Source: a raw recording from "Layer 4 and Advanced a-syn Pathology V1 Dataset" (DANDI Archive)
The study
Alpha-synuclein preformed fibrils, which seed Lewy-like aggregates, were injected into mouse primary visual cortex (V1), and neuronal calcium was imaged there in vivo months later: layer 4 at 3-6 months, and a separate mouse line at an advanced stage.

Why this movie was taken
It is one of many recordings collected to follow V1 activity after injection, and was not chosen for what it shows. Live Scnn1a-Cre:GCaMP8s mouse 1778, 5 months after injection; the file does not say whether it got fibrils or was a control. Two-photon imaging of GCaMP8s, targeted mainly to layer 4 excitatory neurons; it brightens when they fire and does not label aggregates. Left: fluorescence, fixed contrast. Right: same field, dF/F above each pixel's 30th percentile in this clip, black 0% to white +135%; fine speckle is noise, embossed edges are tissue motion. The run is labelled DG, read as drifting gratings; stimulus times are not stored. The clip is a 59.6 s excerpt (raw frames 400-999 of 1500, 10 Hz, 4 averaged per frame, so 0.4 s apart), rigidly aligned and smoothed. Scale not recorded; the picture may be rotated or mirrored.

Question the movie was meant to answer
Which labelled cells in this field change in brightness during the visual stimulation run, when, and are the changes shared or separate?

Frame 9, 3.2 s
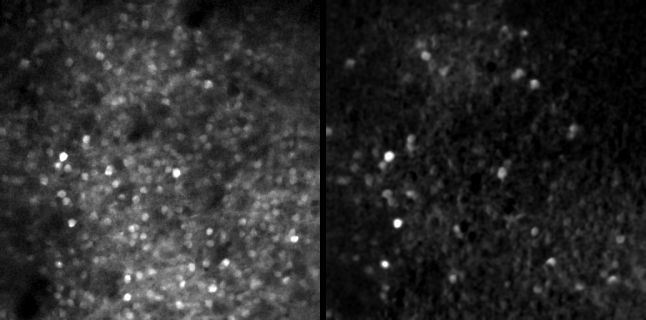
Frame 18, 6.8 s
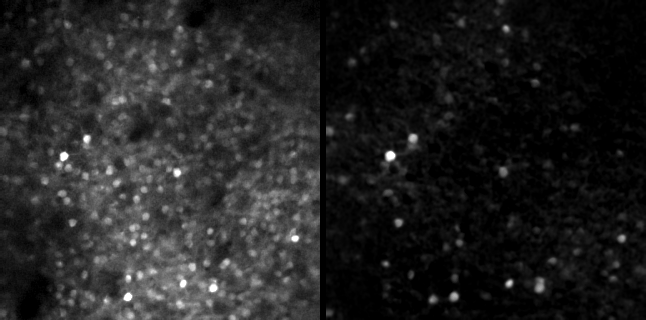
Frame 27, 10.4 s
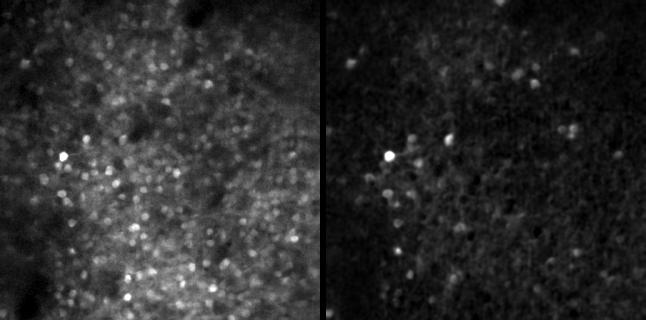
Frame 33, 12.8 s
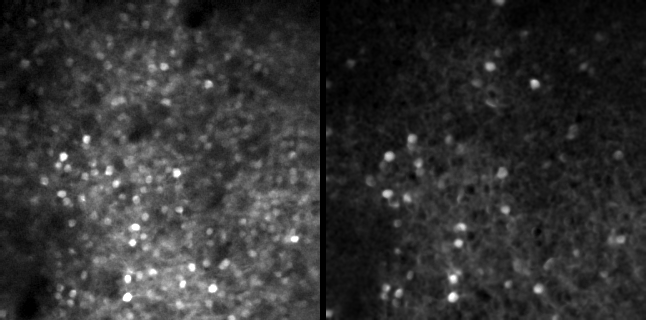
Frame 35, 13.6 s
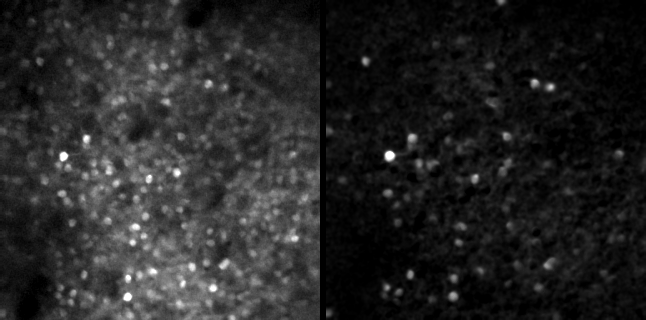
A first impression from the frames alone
An ordered sequence of ensembles seems to replay after about 24 s. Seen in frames: several distinctive groups return in the same order at nearly the same lag. The lower-central pair active at 11.6-12.8 s is active again at 35.6-37.2 s. The central neuron, the pair right of centre and the lower-central set of 16.8 s return at 40.8 s. The upper-flank neuron and the flank neuron that are strong together at 20.4 s are strong together again at 44.0 s. The lower-edge and side-edge group of 24.0 s returns at 45.6-48.4 s. The 3.2 s and 27.2 s frames share the brightest flank neuron, a lower-flank neuron and two cells toward the opposite side. The notes call this turnover and tested mainly a 4.0 s cycle. Inference: about 24 s would be six 4 s cycles, so a repeated series of gratings could drive much of the turnover even though neuropil lacks the 4 s rhythm; an internally repeated sequence is the alternative. The match is imperfect: 8.4-10.4 s does not clearly match 32-34 s, and everything after about 52 s differs. The lags come from a subset of frames.

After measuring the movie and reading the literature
No population-wide 24-second replay; hidden 4-second rhythm
Groups of visual-cortex cells do come back on in this movie, but no 24-second sequence shared by the whole population could be found. Instead 79 of 356 cells switch on in step with a 4-second clock, probably the visual stimulus, and different cells use different moments of its cycle.

What could not be tested comes first: stimulus times are not stored, and only 600 of 1500 raw frames are in the clip. The grating order, and any list longer than half a minute, are therefore open.

The first reader saw layer 4 groups return in order after about 24 s. Some pairings are real: 16.8 and 40.8 s (r=0.38), 24.0 and 47.6 s (r=0.32). Others fail: 3.2 and 27.2 s give r=-0.11, and in 0 of 12 tested pairs was the claimed partner the best match. The seven named cells have best lags from 4 to 40 s, and long plateaus make loose matches easy.

Across 356 neuropil-subtracted somata there is no 24 s peak (p=0.37; 20 s is higher). High-passing gave a tempting bump, but the filter made it: shuffling before filtering gives p=0.21. A planted repeat is reliably found in 40% of cells, and in 20% after filtering, but mostly missed in 10%. So a population-wide replay is not there, while a small subset is not excluded. Block order in slow traces was nominally in the reader's favour (p=0.017-0.083, post hoc) but absent in onsets. No other movie has the repeat, 0 of 5.

Onset patterns do repeat at multiples of 4 s (z=7.1, both halves), more strongly at 20, 8 and 32 s than at 24 s. The comb is in 3 of 3 other gratings runs and 0 of 2 spontaneous runs. Here 79 of 356 cells lock individually; the same mouse's spontaneous run has 35 of 287, above its own controls, so the count is inflated. A second gratings run shows the same field, and 205 matched cells keep similar phases (0.445, null sd 0.052), although only 20 pass in both runs. Phases are scattered in this movie, which explains the unrhythmic neuropil.

Averaging four raw frames makes 4 s exactly ten movie frames, so an encoding rhythm was tested. Detail, frame differences and dark pixels show no ten-frame power here, and the cross-run offset (0.13 s, 0.01-0.23) excludes a clip-frame artefact at 0.4 s. Dark pixels do carry 4 s power in the other gratings runs, where stray light may contribute.

The ordinary account is best: 4 s grating cycles (inferred) recruit subsets of layer 4 cells, without a detectable 24 s order, over slow activity of unknown cause. Grating-driven layer 4 cells are in print (PMC7092962), as are recurring V1 ensembles (PMC8376248). Injection status is unknown, so no link to pathology is claimed.

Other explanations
1. Fixed grating list repeating every 24 s, about 5%. For: six cycles of 4 s; trial-lag 6 nominal p=0.03. Against: lag 5 equal; lag 6 p=0.90, 1.00, 0.23 in other gratings runs; no common trial order with the same-field run (family-wise p=0.55). A list longer than half the clip or re-randomised is untested.
2. Internal ordered replay in a small subset, about 7%. For: slow-trace block order p=0.017-0.083; a repeat in 10% of cells would mostly be missed. Against: windows chosen after the fact; absent in onsets.
3. Slow state or arousal changes giving recurring block patterns (about 15-20 with 33-37 s; 24 with 45-50 s), about 50% as a contributor, not exclusive. For: recurrence map. Untested: no running or pupil data.
4. Processing. Four raw frames averaged gives exactly 10 frames per 4 s, so a codec or averaging rhythm had to be tested. Against it in this movie: no 10-frame power in high-frequency detail (0.0), frame differences (1.0) or dark pixels (0.6); a clip-frame artefact predicts a cross-run offset of +0.4 s, outside the 0.01-0.23 s interval; spontaneous runs processed alike lack the comb. Under 3%.
5. Filter artefact for the high-pass 20-24 s bump: shown.
6. Motion, focus, splicing: residual shifts at most 0.5 px, focus-activity correlation -0.30, no duplicate frames. Not fully excluded as a minor contributor.

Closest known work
PMC7092962 (opened), nearest: drifting gratings drive about 90% of mouse V1 layer 4 cells, with orientation and direction tuning. Same: layer 4 cells switched on by gratings. Differs: not the fibril model, known stimulus times, 6.5 s gratings with 13 s blanks. Left as new: only that the cell phases are scattered in one run and bunched in another run of the same field, which is a detail.
PMC8376248 (opened): V1 ensembles recur in spontaneous and grating-evoked activity. Differs: layer 2/3; the passages read report no ordered sequence at a fixed lag of tens of seconds.
PMC8643497 (opened): fibril-seeded mice show raised activity and whisking-linked correlation in somatosensory layer 2/3. Differs: other area, no sequences; this mouse's injection is unknown.
PMC12061478 (abstract only): backward replay in human brain after visual sequences; different species and method.

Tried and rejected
Block-permuted lag curves. First 52 s only. High-pass filtering: nominal p=0.010 at 24 s and family-wise 0.036 at 20 s, rejected because the filter makes the bump. Independent circular shifts of cells, the control suggested by the first reader: z about 9 across 22-26 s, rejected because shifts keep each cell's own autocorrelation and treat correlated cells as independent. Trial-lag matrices. Block order. Cross-run order in slow traces: family-wise p=0.038 at -12 s, rejected as slow blocks because onset and trial versions are null. Earlier sensitivity estimate of 10% of cells, withdrawn after a check.

